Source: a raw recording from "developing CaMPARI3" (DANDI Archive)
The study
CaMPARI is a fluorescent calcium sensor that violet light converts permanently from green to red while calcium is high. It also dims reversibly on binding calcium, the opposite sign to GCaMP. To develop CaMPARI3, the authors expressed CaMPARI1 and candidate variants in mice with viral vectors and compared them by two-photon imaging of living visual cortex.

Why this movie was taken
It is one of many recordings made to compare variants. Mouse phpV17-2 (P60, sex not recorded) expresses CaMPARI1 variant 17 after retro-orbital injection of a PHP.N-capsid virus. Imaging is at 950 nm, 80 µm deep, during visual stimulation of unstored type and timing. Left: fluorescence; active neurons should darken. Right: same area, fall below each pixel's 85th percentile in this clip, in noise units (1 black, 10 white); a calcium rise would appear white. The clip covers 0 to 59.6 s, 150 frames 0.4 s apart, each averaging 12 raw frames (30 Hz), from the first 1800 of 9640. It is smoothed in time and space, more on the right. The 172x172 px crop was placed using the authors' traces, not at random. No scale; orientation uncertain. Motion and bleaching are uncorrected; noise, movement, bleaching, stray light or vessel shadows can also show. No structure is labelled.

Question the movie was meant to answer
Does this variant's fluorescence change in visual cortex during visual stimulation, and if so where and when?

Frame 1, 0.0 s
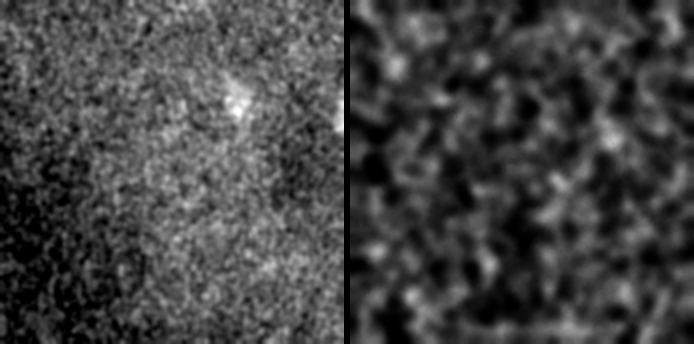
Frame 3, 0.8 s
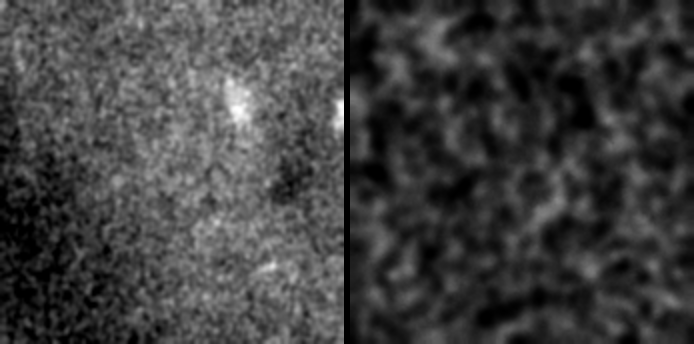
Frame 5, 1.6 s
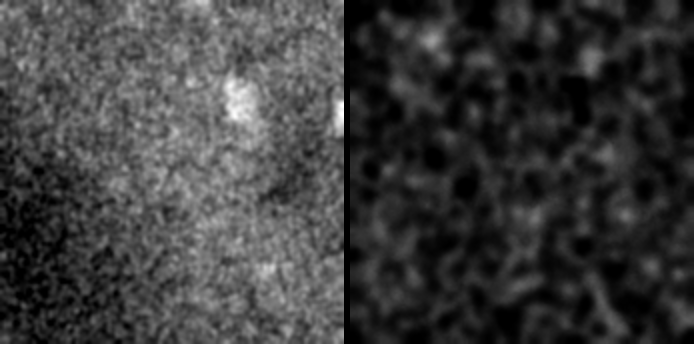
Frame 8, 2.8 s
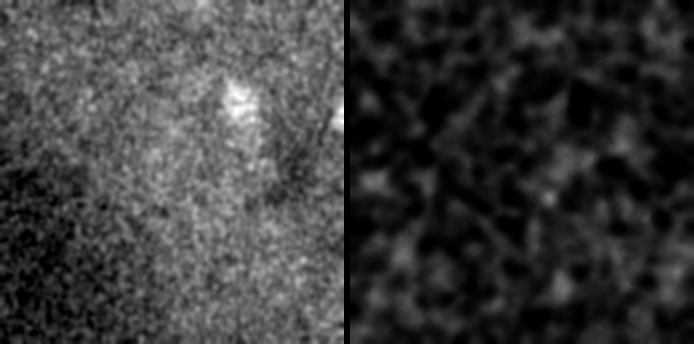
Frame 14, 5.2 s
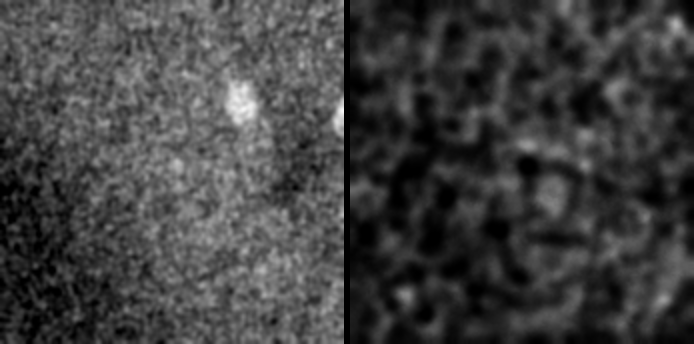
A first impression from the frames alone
Shared dips of a few percent recur about every eight seconds. Frames: the neuropil dims and recovers together, with main troughs near 6, 13, 22, 29, 37.6, 45.6 and 54 s. The summary found the same phase in four of five other recordings, counted from recording start. Inference: this locking favours an external clock, probably the repeated stimulus, over free-running vasomotion or arousal. Knowledge: visual stimulation can also dim calcium-insensitive GFP through blood absorption, so timing alone does not show calcium.

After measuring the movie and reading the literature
Neuropil dims every eight seconds, matching grating timing
In five of six recordings (three of four mice) of mouse visual cortex, the sensor's background glow dips by about 1 to 4 percent every eight seconds, counted from the start of recording; this matches the grating timing of a closely related study, but the stimulus log is missing and it is untested how much of the dip is nerve-cell calcium and how much is blood.

Some tests could not be run. The stimulus log, a screen-off recording and a calcium-insensitive sensor are all absent, so the cause of the dips is inferred and their mechanism untested.

The background glow in this field, which comes from fine nerve-cell processes, does dim and recover together about every eight seconds. Troughs come at 6.2, 13.4, 22.2, 29.4, 37.8, 45.8 and 54.2 s, in seven of seven cycles. The average fall is 1.8% of raw counts, about 3% after removing an estimated detector offset. It explains under half of the slow variation.

The timing is tied to the start of recording. With the period left free between 4 and 16 s, all six movies together choose 8.0 s (p 0.0005), and still 7.95-8.0 s when any one mouse is left out. A phase taken only from other mice predicts the dips in five of six movies, seven of seven cycles each. These come from three of four mice. Variant 12 is weak and not significant alone, and variant 14 does not lock. Dropping the largest cycle changes little, so selecting excerpts around a dip did not create the rhythm; averaging could not give different mice one phase.

A rhythm generated within each animal should not share a phase across mice, so an outside clock is needed. A closely related CaMPARI paper gives the likely one: gratings in eight directions for 4 s, then 4 or 8 s of gray, five repeats (PMC9871923). With 4 s gray that takes 320 s; these recordings last 321 s. This is arithmetic, not a log.

What carries the dimming is less certain. CaMPARI dims when calcium rises, but gratings also dim calcium-insensitive GFP here, attributed to blood absorption (PMC12119086). For calcium: the darkest pixels dim less than neuropil in four of five locked movies, and four of nine cell bodies dim clearly more than neuropil. Against: one cell body dims clearly less and four show no clear difference, including both in this movie, which tend lower. Structure beyond brightness repeats in all five, but weakly in four. In this movie a uniform fractional fall over an unmodulated background fits most of the map, so diluted shadows could mislead. The vessel width test had little power. I put calcium as the larger part at 60%.

The first reader's observation is confirmed, and its cautious interpretation holds: outside timing is well supported and does not prove calcium. Grating responses in neuropil are established with other indicators (PMC5519560), and some CaMPARI1 cell bodies are known to dim to gratings (PMC9871923). What is left as new is the compartment and the variants. No source paper was found.

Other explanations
1. Stimulus-locked blood absorption as the larger part, about 35%. For: gratings lower calcium-insensitive GFP in two-photon V1 imaging (PMC12119086); a near-uniform fractional fall fits main. Against: 4 of 9 cell bodies dim more than neuropil; V17-3 80 um has strong structure beyond brightness; the one dark spot measured in main did not widen (area 0.219 vs 0.207, p 0.44, low power).
2. Free-running vasomotion, breathing or arousal as the clock, about 4%. Against: phase predicted from other mice in 5 of 6 movies. V14-4 could be this.
3. Laser or detector cycle started with acquisition, about 3%. Against: unequal falls within a field; absent in V14-4.
4. Screen light in the detector, about 1%. It would add similar counts everywhere; in main dark pixels change by 0.6 counts, neuropil by 4.1.
5. Sideways movement, about 1% (shifts under half a pixel). Axial movement locked to the stimulus was not tested.
6. Processing: 12-frame averaging and 0.4 s smoothing could alias a faster rhythm into a slow one, but not with one phase across mice; excerpting is answered by dropping the largest cycle.

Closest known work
Nearest: PMC9871923 (opened). CaMPARI1/2 in V1, 950 nm, 4 s gratings with 4 or 8 s gray; some somata dim during stimuli, median amplitude -0.105 for CaMPARI1. Same sign and apparently same protocol. Left as new: neuropil rather than somata, variants 12 and 17, systemic virus.
PMC5519560 (opened): neuropil responses to gratings in mouse V1 with OGB and GCaMP6s, stronger and more reliable than somata, coherent over at least 200 um. Same phenomenon, positive indicators.
PMC12119086 (opened): gratings reduce calcium-insensitive GFP in two-photon V1 imaging; the main rival, same sign.
PMC6202339 (opened): CaMPARI2 green responses to 4 s gratings + 8 s blank, with neuropil correction; somata.
PMC10570384 (opened): similar stimulus set-up (blue-covered screen); 4 s + 4 s gratings for jGCaMP7s.

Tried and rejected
A trial length of 241/30 = 8.033 s (9640/40) fits slightly less coherently (0.553 vs 0.565) and spreads the phases of late clips. My first joint test fixed the period at 8 s and chose windows after seeing the data; a check replaces it with a free period and templates from other mice. Estimating the offset from fall-versus-brightness lines was rejected as circular; photon transfer gave 80-137 counts in the locked movies and was unreliable in V14-4; it cannot remove stray light. The claim that cell bodies generally dim more than neuropil was dropped: 4 of 9 do, 1 does less, 4 unclear. Residual r 0.36, 0.41 and 0.76 in a check included cell bodies and smoothing; V12-3 and V17-2 120 um gave only 0.20 and 0.12 there; a check on neuropil blocks replaces them. Vessel width was inconclusive. Fall times cannot separate blood from calcium without the stimulus onset. Direction tuning was not tested: too few repeats per clip.

